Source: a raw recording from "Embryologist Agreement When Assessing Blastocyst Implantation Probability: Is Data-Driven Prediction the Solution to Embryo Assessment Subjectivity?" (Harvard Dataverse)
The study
143 time-lapse recordings, each of one human IVF embryo. Embryologists and a model graded the videos for implantation probability. There are no treatment or control groups, and this embryo's grade and outcome are not given.

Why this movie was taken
It is one of the collection, made so that embryos could be assessed from video; it was not picked for any event and may be uneventful. One living embryo lies in a round culture microwell of a time-lapse incubator (EmbryoScope-type, inferred). Grey is label-free transmitted light at one focal plane; there is no fluorescent marker. The large ring is the well wall. 470 frames, about 15.0 min apart, run from 0.4 h to 117.6 h on the instrument's clock (zero not stated; inferred: insemination). Frame 100 = 25.1 h, 200 = 50.2 h, 300 = 75.2 h, 400 = 100.2 h. No stimulus is recorded; insemination method, culture conditions and pixel size are unknown. The 687 source frames were resampled to even steps (nearest frame), shrunk from compressed video, given one fixed contrast and not registered; corner labels are blanked. Abrupt whole-field changes in position, focus or brightness are probably from the instrument or dish handling. Anything outside the focal plane may be missed.

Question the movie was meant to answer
How does this embryo's appearance change over the recording, and when does each visible change happen?

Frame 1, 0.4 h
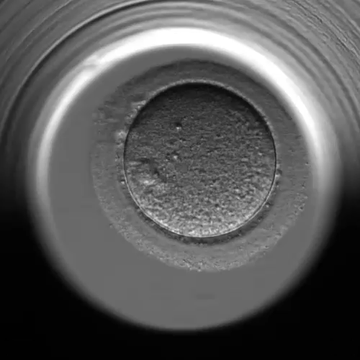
The system is one human egg at the start of IVF culture, a single very large cell inside its zona pellucida, the glycoprotein coat that shows here as the broad, finely textured ring around it. In human eggs generally, sperm entry triggers calcium oscillations that release cortical granules, complete meiosis II and expel a second polar body. Two pronuclei then form, meet and break down before the first mitosis. Cleavage partitions the stored cytoplasm without growth, running largely on maternal RNA and protein until the embryonic genome takes over around the four- to eight-cell stage. Compaction and blastocyst formation follow if development continues. The recording asks which of these steps this embryo reaches, and when.

At 0.4 h the cell is undivided and round, its membrane smooth and close to the zona, so the perivitelline space is narrow. The cytoplasm is granular with a few small inclusions, and no pronucleus is visible, as expected if the clock starts at insemination. An uneven patch near one side of the cortex could be a local organelle cluster or, if sperm was injected, a trace of the needle; I can't tell which. No polar body is clearly resolved in this focal plane, so neither meiotic stage nor fertilization can be confirmed yet.

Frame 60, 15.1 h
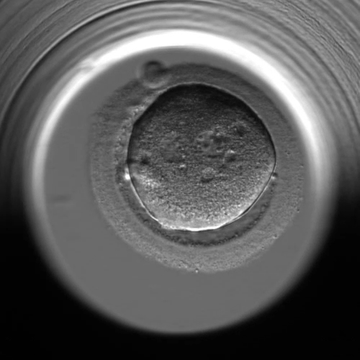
The egg has been fertilized and is assembling two pronuclei. From about 14.1 to 14.4 h two pale, rounded discs lie side by side in the central cytoplasm, each with several small dots that are probably nucleolar precursor bodies; both are fainter at 15.1 h, perhaps because they drift through focus. Two such nuclei are what one maternal and one paternal chromosome set would give after meiosis II, although no second polar body can be identified to confirm it. They emerge among several other small round bodies that are faint at 7.9 h and distinct by 10.1 h, three or so larger ones among smaller vesicles. These lack internal dots, so vacuoles or smooth endoplasmic reticulum clusters fit better than extra nuclei.

The cell also shrinks slightly within the first 3 to 8 h, widening the perivitelline space, and its outline becomes flattened in places. Fluid loss and a contracting actin cortex, both known after egg activation, could explain this. The cortical patch persists, with a bright spot beside it that I cannot identify as a polar body. From about 10.6 h a small rounded body appears at the outer face of the zona and swells over the next two hours; it could be a vesicle pushed through a gap in the coat or something attached to it. No cleavage has begun.

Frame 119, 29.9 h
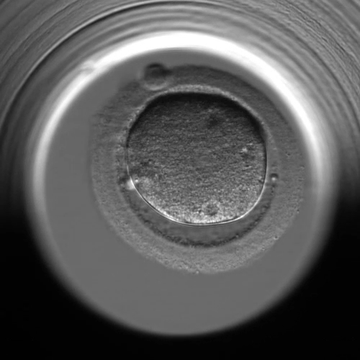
The zygote brings its two pronuclei together and dissolves them, so it has entered its first mitosis. Still slightly apart at 16.6 to 17.6 h, the pronuclei touch by about 18.9 h, and their precursor bodies cluster along the shared border through 19.6 to 24.9 h. In human zygotes this clustering accompanies chromatin gathering near the centrosomes, where dynein-driven transport brings the pronuclei together. By 26 to 27 h one pronucleus partly overlies the other. Both are still whole at 27.1 h and both are gone at 27.4 h, so their envelopes break down within one 15-minute step, as expected when CDK1 activity rises; a faint smooth area remains centrally, possibly the spindle region.

The other round bodies grow until about 24 h, lack the many precursor bodies of the pronuclei, and at least two remain, smaller and more peripheral, after pronuclear breakdown. Surviving the breakdown of both pronuclei makes them unlikely to be nuclei; vacuoles or smooth ER clusters fit better.

By 29.9 h the cell profile is smaller and squarer, perhaps from mitotic cortical tension or a shape change out of plane. No cleavage furrow is visible yet.

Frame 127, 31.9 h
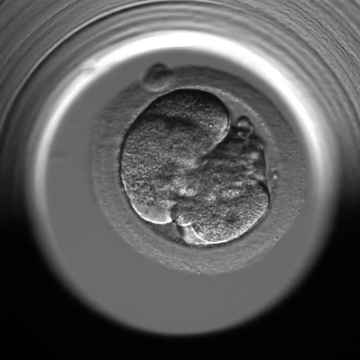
The zygote has carried out its first cytokinesis: still undivided at 30.1 h, it is split by a deep cleft into two large, slightly unequal lobes by 30.6 h. In animal cells generally, the anaphase spindle activates RhoA at the equator, assembling the actomyosin ring that draws in such a furrow. One round vacuole-like body ends up in each lobe, as expected if they are passively partitioned cytoplasmic inclusions.

The division is untidy. Small membrane-bound bodies and blebs appear at both ends of the cleft at 30.6 h, probably cytoplasm pinched off by an unstable cortex, although some could be polar bodies.

The lobes then press together, and by 31.6 to 31.9 h the cortex is ruffled and a new crease crosses the larger lobe while the original boundary blurs. This could be a second furrow making a third cell, partial regression of the first furrow, or overlapping cells still relaxing after mitosis. A stable two-cell stage is therefore not yet established.

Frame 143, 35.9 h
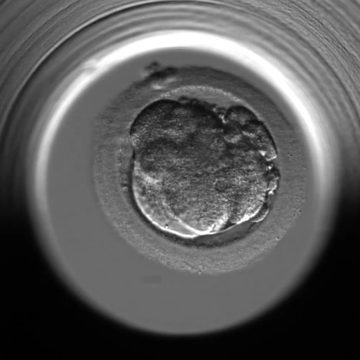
The embryo's cortex keeps furrowing after the first cytokinesis, so its two-cell stage is still not settled. By 32.6 h the larger lobe is notched on its outer side; the notch deepens by 33.1 h, and by 33.9 h an elongated, cell-sized lobe stands apart from a large rounded mass in which other outlines overlap. Three such profiles within about 3 h would be too fast for a normal two-cell stage, which usually lasts about 10 to 12 h in human embryos. A tripolar mitosis, relatively common in early human cleavage [PMC5575028], could make a third cell, but unstable furrows that match no set of chromosomes would look the same, and no chromosomes are visible here. Some lobes may still be connected.

Shape change slows after 33.9 h. By 35.9 h the elongated lobe has rounded and pressed against its neighbours and the notch is already shallower, as cortical tension relaxes and either contact spreads or the furrow regresses. Meanwhile blebs beside the cleft become a cluster of fragments, probably removing cytoplasm from the cells. A small round body in the central mass could be a nucleus or a vacuole. The rounded body on the outer face of the zona flattens to a dark spot between 34.6 and 35.9 h, which suggests a vesicle losing volume.

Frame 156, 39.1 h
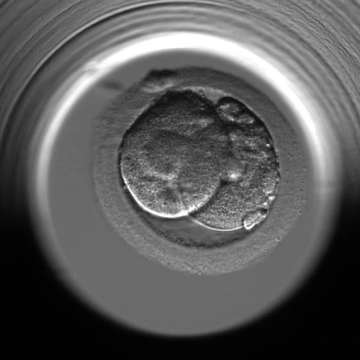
The embryo is settling into interphase-like shape change rather than dividing again. Its cells relax, spread against one another and round up as a group. The outer notch in the large mass is nearly gone by 36.4 h, and by 37.4 h that mass has a smooth, continuous outline, while its border with the neighbouring cell sharpens. Regression of an incomplete furrow explains this best, and would leave shared cytoplasm and perhaps several nuclei; falling cortical tension and adhesion, probably E-cadherin based, could also flatten separate cells together. A faint internal crease near the lower edge runs smoothly on into the neighbour's outer curve, so it is probably that cell's margin seen through the larger one, not an unfinished furrow. The embryo now reads as two main cells with fragments.

The small round body stays by the sharpening border until about 37 h and is then lost from view; this position makes a nucleus less likely. Several blebs along the outer edge flatten and become less distinct, possibly by resorption, while other fragments remain. Between 38.6 and 39.1 h the two main profiles shift apart at their lower edge, without a new furrow.

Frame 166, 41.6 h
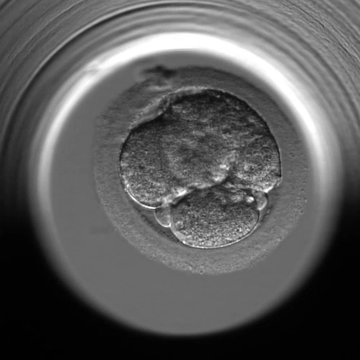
The embryo has entered its second round of cleavage. The smaller of the two main cells rounds up by 40.4 h, its border standing out sharply against the adjoining fragments, as expected when mitosis raises cortical tension. By 40.9 h a cleft crosses its territory, and by 41.6 h a compact daughter-sized cell is set off beneath the rest. Clear blebs swell at both ends of this cleft and persist as small rounded bodies, so furrowing again probably sheds cytoplasm.

The larger cell keeps a smooth, rounded central zone through 41.1 h, perhaps a nucleus, a spindle region or an overlapping outline. At 41.6 h that zone is less distinct and a new notch indents the opposite outer edge, with a faint boundary running inward. This suggests its own division is starting, though cells sliding over one another could look the same.

This cleavage comes about 10 h after the first, close to a normal two-cell interval, so the transient furrows that followed the first division did not add or advance a cell cycle. At least three profiles are now present.

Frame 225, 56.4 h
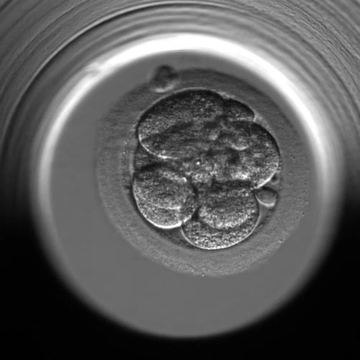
The embryo completes its second cleavage round, rests at about four cells, then cleaves a third time. The larger cell's furrow deepens and sets off a separate cell at 41.9 h, within an hour of its sister's division. Four large cells and a small fragment or minor cell stay in nearly the same arrangement through 48.9 h, around a narrow central gap. This calm probably covers DNA replication and growing reliance on embryonic transcription, which in human embryos rises around the four- to eight-cell stage; neither is visible here.

Activity returns gradually. By 51.4 h the border between two neighbouring cells becomes irregular, and at 53.9 h their outlines blur together while another cell rounds up and its clefts deepen, consistent with mitotic cortical tension. The round itself is abrupt: between 54.1 and 54.9 h new clefts cut several cells almost together, and smaller, overlapping profiles replace the large ones, including a compact cell and a second contour over the lowest cell. I count at least five cells, probably more. Coming about 12 to 14 h after the second round, this fits one full cell cycle, so the early irregular furrowing has not stopped cycling. The body on the outer face of the zona rounds up again from about 52 to 54 h.

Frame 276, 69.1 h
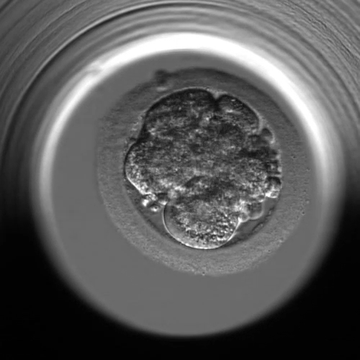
The embryo settles after its third cleavage round, then reshapes again untidily, with its cells shedding cytoplasm. Between 56.6 and 57.6 h the cell beside the existing fragment pulls back from the zona and pinches off a small round body, while the stacked profiles at the lower end come to read as one rounded cell with an inner contour concentric with its membrane. That contour could be one daughter overlying its sister, a furrow that regressed, or organelles drawn inward from a clearer cortex. The arrangement then changes little until about 62 h.

By 62.9 h blebs spread from the irregular cell to the lowest cell's flank. Rounder cells with clear borders emerge by 64.9 to 66.9 h, while separate fragments accumulate along that flank. Unstable actomyosin could cause both, in mitosis or as stress-related blebbing without division.

From 68.6 to 69.1 h a new notch splits the mass opposite the lowest cell, another fragment cluster is present, and internal borders blur. About 14 h after the third round, this could be the next division beginning; overlapping cells are the alternative, and early compaction is less likely because the outline is still lobed. I cannot count the cells reliably. The body on the zona shrinks again after about 60 h.

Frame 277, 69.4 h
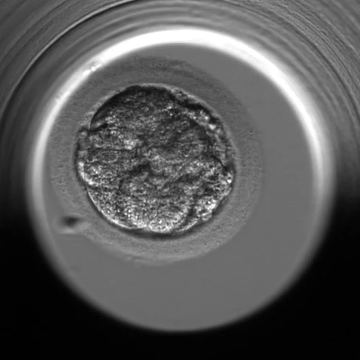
The embryo probably has not reorganized itself in these 15 minutes; it has been moved and turned, so we now see its cells from another side. The whole zona shifts to a new place in the well, and the well image moves slightly too. The dark body that sat on the zona is gone from its old place, and a dark spot now lies at another part of the rim; it may be the same body carried round, or a new mark. Handling of the dish on day 3 would explain the shift, perhaps for fresh medium or to open the zona with a laser: in another embryo of this collection a slit crosses the zona after similar handling at 70.6 h. No slit is clear here.

The new view shows several broad cells pressed together, with thin, straight borders between neighbours and overlapping curved contours, which supports real cleavage beyond four cells rather than blebbing alone. I still can't count them firmly. A faint oval outline beneath one straight border could be an interphase nucleus.

The cell mass looks rounder and fills more of the zona, but that is too sudden to call compaction, since tilt could hide the lobes and clefts seen at 69.1 h. Fragments remain along one flank, so they have not been cleared. Individual cells cannot be traced across this break.

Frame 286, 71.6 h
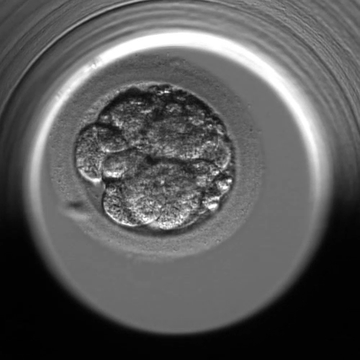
The embryo is actively cleaving again, and its cells are rounding and moving apart rather than compacting. On the side away from the fragments, the flat cells seen at 69.4 h become separate rounded profiles by 70.1 h. By 70.4 h they have drawn inward, leaving a pale lobe against the zona, either a bleb or part of an out-of-focus cell. The faint oval I suggested was a nucleus is no longer clear, which would fit envelope breakdown but also a focus change.

The quickest reshaping follows 70.9 h. A broad cell bulges outward by 71.4 h, and at 71.6 h this region holds an outer rounded cell with two smaller profiles beside it, above a deep notch. Mitotic tension and cytokinesis probably drive this, although blebbing or sliding cells could contribute. The central gap also lengthens into a cleft between the two halves.

At least six cell-sized profiles are likely, but overlap and persistent fragments prevent a firm count. The renewed lobing argues against compaction having begun at 69.4 h.

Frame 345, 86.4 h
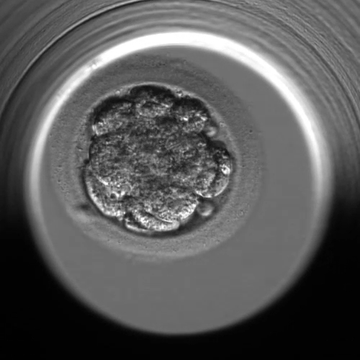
The embryo divides once more in view, compacts into a morula, and then its outer cells bulge out again. The separate cells of 71.6 h press together by 74.1 h, but between 75.1 and 75.9 h one large round cell is replaced by two, with a boundary between them and a notch on their outer side. Borders blur from 76.6 h, and by 78.9 h most cells form one smooth-edged mass. In mammalian embryos generally, E-cadherin adhesion and actomyosin tension at the free surface draw cells together like this. Compaction is incomplete: a lobe that was granular at 75 h stands pale outside the mass at 76.6 to 78.9 h, a similar one lies lower at 81.4 h, and fragments remain along the opposite flank. These may be excluded cells, blebs or shed cytoplasm.

The mass stays fairly smooth through 83.9 h, but by 86.4 h several small, rounded cells scallop its edge, while internal borders remain largely indistinct. Outer cells rounding up for another division, or partial decompaction, could explain this. The smaller profiles suggest further cleavage, but I can't count them. A small round inclusion in one outer cell is probably a vacuole; no blastocoel is visible yet.

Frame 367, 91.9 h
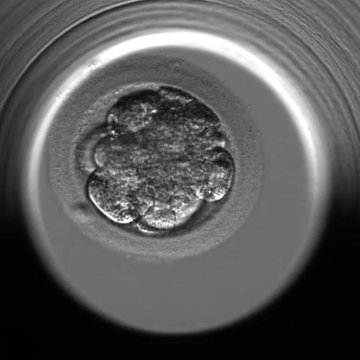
The embryo remains a partly compacted morula, with its outer cells still pulling and bulging while its core stays joined. The upper scallops merge and re-form: a cleft opens between two groups by 90.1 h, and by 91.9 h that edge is smoother. The outer cell on the flank opposite the pale lobe bulges out at 88.1 h and stays rounded. Shifting actomyosin tension and adhesion probably drive this, with some divisions possible, although I see no clear cytokinesis. This favours ongoing remodelling over lasting decompaction at 86.4 h.

From 90.1 h, cells on one side draw away from the zona, exposing a clear, curved lobe that is distinct by 91.9 h. It could be a bleb, an excluded cell or fluid held under a thin membrane. Small facets, perhaps cell borders or vesicles, and a smooth pale patch also appear near the lower edge. These could precede cavitation, in which Na⁺/K⁺-ATPase-driven fluid transport opens a blastocoel, but the embryo has not expanded, the zona has not thinned and no definite cavity is visible.

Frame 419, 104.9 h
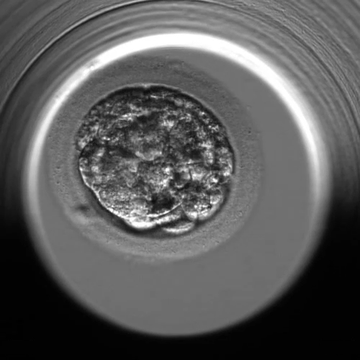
The embryo recompacts and then probably begins to form a blastocyst. At 93.6 h it reshapes abruptly: within 15 minutes the pale lobe nearly disappears, a gap opens along the lower flank and one cell stands out round at the lower edge, perhaps in mitosis. Loss of fluid from the lobe or a contraction of the mass could do this. By 96.1 to 98.4 h the scallops are merging, and by 100.6 h the core is a smooth, nearly round mass, as tightening junctions and surface tension would produce. The facets and pale patch of 91.9 h have gone, so they were not lasting cavities.

A pale lobe stands at the same flank again by 97 h and sharpens by 100.6 h into a granular, rounded body outside the mass, which favours an excluded cell or large fragment over trapped fluid alone. It presses against the mass by 102.6 h and is no longer separate at 104.9 h, through incorporation or overlap.

From about 101 h the interior turns patchy, and by 104.9 h the embryo has spread into most of the perivitelline space, with curved internal contours beneath a peripheral cell layer. Sodium-driven fluid uptake into small cavities probably explains this, although no single clear blastocoel is visible, and the zona has not obviously thinned. Fragments persist at the lower edge.

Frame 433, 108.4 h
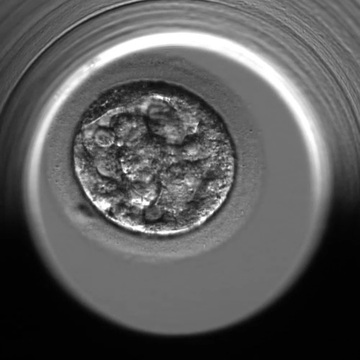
The embryo is cavitating, and its growing volume now presses it against the zona almost all the way round. The notches and the flattened fragment at the lower edge are smoothed away between 104.9 and 107.1 h, while the embryo widens only slightly. Fluid drawn in behind sealed outer-cell junctions would round it up like this, although cell spreading could contribute.

From 106.1 h a sharp border separates a dark, granular crescent beneath the zona from the rest, and it persists as the embryo fills out. This could be stretched trophectoderm, or the granular body last seen outside the mass, now squeezed flat; its texture and position make the second plausible, so incorporation is not established.

Inside, rounded cells become distinct by 107.9 to 108.4 h, and a smooth pocket opens beneath the upper cell layer in the same half hour, the first definite fluid space in this plane. Smaller smooth areas lie between other cells. A small ringed body, clear from 107.1 h, may be a vacuole or a trapped fragment. The pocket does not yet dominate, no distinct inner cell mass is visible, and the zona remains thick, so this is an early blastocyst.

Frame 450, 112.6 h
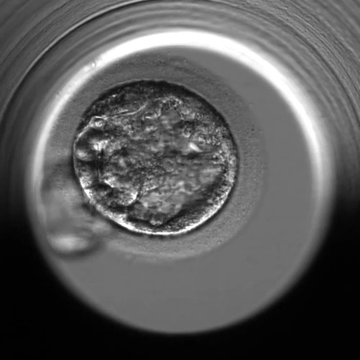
The embryo now behaves as a cavitating blastocyst, filling, collapsing, refilling and herniating through what is probably a gap in its zona. The smooth pocket under the upper cell layer enlarges through 109.9 h, while from 108.9 h a rounded vesicle swells outside the embryo at the dark spot in the zona. Between 110.1 and 110.4 h the main mass shrinks from the zona, its pocket closes and the vesicle vanishes, so they probably share fluid pressure. Leaking junctions or actomyosin contraction could release that fluid. The embryo refills the zona by 111.1 h, too fast to be growth; resealed junctions and Na⁺/K⁺-ATPase-driven water uptake probably explain this.

The collapse leaves granular, partly compartmented material against the upper zona, favouring excluded cells or fragments over trophectoderm for the earlier crescent.

The outgrowth re-emerges from about 112 h; by 112.6 h it is larger, blurred and reaches the well wall, and the interior is smoother. Pressure escaping there could explain why the zona stays thick. The gap may have been made at the 69.4 h handling: another embryo of this collection gains a slit across its zona at day-3 handling and later herniates exactly there. An older gap is also possible, because a rounded body sat on this zona and changed volume from 10.6 h onward. I can't decide between them, nor see a distinct inner cell mass.

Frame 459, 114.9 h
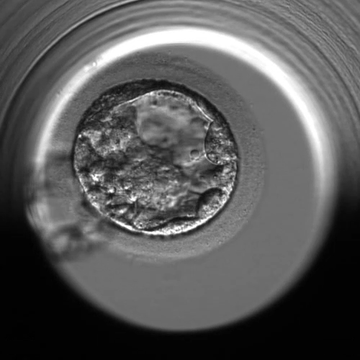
The embryo is gathering its fluid into one dominant cavity, larger than the pocket lost at 110.4 h. A smooth pocket opens beneath the upper cell layer at 112.9 h, spreads quickly through 113.9 h and then changes more slowly, bounded by a thin, taut wall. A second smooth area toward the lower edge, already broad at 112.6 h, shrinks to a narrow strip by 114.4 h and is largely granular by 114.9 h. In early mouse embryos, small pressurized lumens exchange fluid and coarsen into one (modelled in [PMC8445475]); coalescence of that kind probably adds to pumped fluid here, although cells moving into focus could also hide the lower pocket.

A granular cell now bulges into the cavity from one side. The cells opposite form a broad, uneven mass that may contain the inner cell mass, but no compact one stands out.

The outgrowth beyond the zona loses its smooth bulge and becomes crumpled and patchy, suggesting partial deflation or emerging cells. The zona is still thick, consistent with pressure escaping there.

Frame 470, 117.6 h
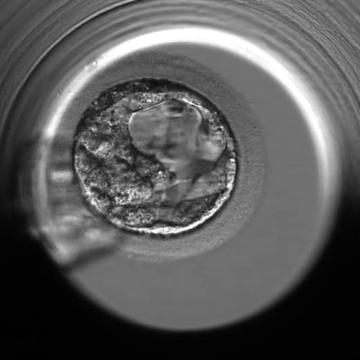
The embryo remains a cavitated blastocyst and keeps remodelling the cells around its blastocoel while more material herniates through the zona. The granular cell bulging into the cavity at 114.9 h loses its rounded outline by 115.4 h, and the small lower pocket disappears by 115.9 h. From 116.4 h the cavity reaches toward that flank, and by 117.1 h thin, straight borders cross the lower area, probably stretched trophectoderm or walls between fluid spaces. Pumped fluid and pressure probably flatten these cells, although movement through focus could contribute.

Outside, the crumpled outgrowth rounds up again by 115.9 to 116.6 h, then spreads farther along the well wall by 117.6 h, so the deflation I suggested was temporary at most. The cavity's upper wall meanwhile draws inward beneath a thicker granular layer, perhaps as fluid shifts into the outgrowth or cells contract.

The recording ends with a blastocyst partly herniated through a still-thick zona. The broad mass opposite may include the inner cell mass, but that remains unconfirmed.

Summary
A fertilized human egg divides its stored cytoplasm without growing, then joins its cells into an epithelium that can hold pumped fluid. Here two pronuclei with probable nucleolar precursor bodies appear by 14.1 to 14.4 h, touch by about 18.9 h and are gone by 27.4 h. The first furrow cuts between 30.1 and 30.6 h, but extra furrows and blebs follow, and the extra boundaries fade by 36 to 37 h, probably through regression. A second round at 40.9 to 41.9 h gives about four cells, and a third at 54.1 to 54.9 h gives five or more. Later cleavage is fragmented and hard to count, with further divisions near 71.6 and 75.6 h. Cells flatten together by 79 h, bulge out again near 86 h and recompact by 100.6 h. The interior turns patchy from about 101 h and a first fluid pocket opens at 107.9 to 108.4 h. The embryo collapses at 110.1 to 110.4 h, refills by 111.1 h, opens a larger blastocoel from 112.9 h, and ends at 117.6 h as a blastocyst partly herniated through a still-thick zona. Cadherin adhesion, actomyosin tension and ion-driven water uptake probably drive these later changes, but none was measured.

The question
The movie answers this partly. It clearly shows the order egg, pronuclei, cleavage, compacted morula, cavitated blastocyst. Well-timed changes are pronuclear loss (27.1 to 27.4 h), the first furrow (30.1 to 30.6 h), the second and third rounds (40.9 to 41.9 h and 54.1 to 54.9 h), collapse (110.1 to 110.4 h), refilling (by 111.1 h) and opening of the main blastocoel (112.9 to 113.9 h). The 0.4, 35.9, 104.9 and 117.6 h frames show the single cell, the irregular early cleavage with fragments, the patchy interior before a clear cavity, and the blastocoel with its outgrowth. Cell counts after four cells, the start of cavitation and the inner cell mass remain uncertain because cells overlap in one focal plane. The turn at 69.4 h also breaks cell tracing. Implantation potential cannot be read from this.

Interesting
First, the embryo forms a blastocyst despite abnormal early furrowing (31.4 to 36 h), and its next two rounds still come about 10 and 13 h apart. Failed furrows could leave multinucleated or aneuploid cells, some later excluded. I am fairly sure of the irregularity, but unsure of its cause. Live imaging of DNA and membrane in research embryos, with single-cell sequencing, would test this.

Second, a granular body outside the morula (distinct at 100.6 h) and granular material against the zona at 110.4 h suggest that some cells or fragments never joined the epithelium. In other human embryos, cells excluded from blastocysts often carry large chromosome losses [PMC5575028]. That the two sightings here are the same material, or abnormal cells, is a guess. Three-dimensional tracking and sequencing of excluded and incorporated material could decide.

Third, the outgrowth emerges at a dark spot on a zona that stays thick. Escape through a local gap could relieve the pressure that normally thins it. The gap may have been opened at the 69.4 h handling: another embryo of this collection gains a slit across its zona on day 3 and herniates there. But a rounded body already sits on this zona from 10.6 h, flattening near 35 h and swelling again near 52 to 60 h, so an older gap is possible; continuity across the turn is unproven. Herniation is likely, the gap's origin unknown. Procedure records, zona imaging and comparing intact with breached zonae would help.

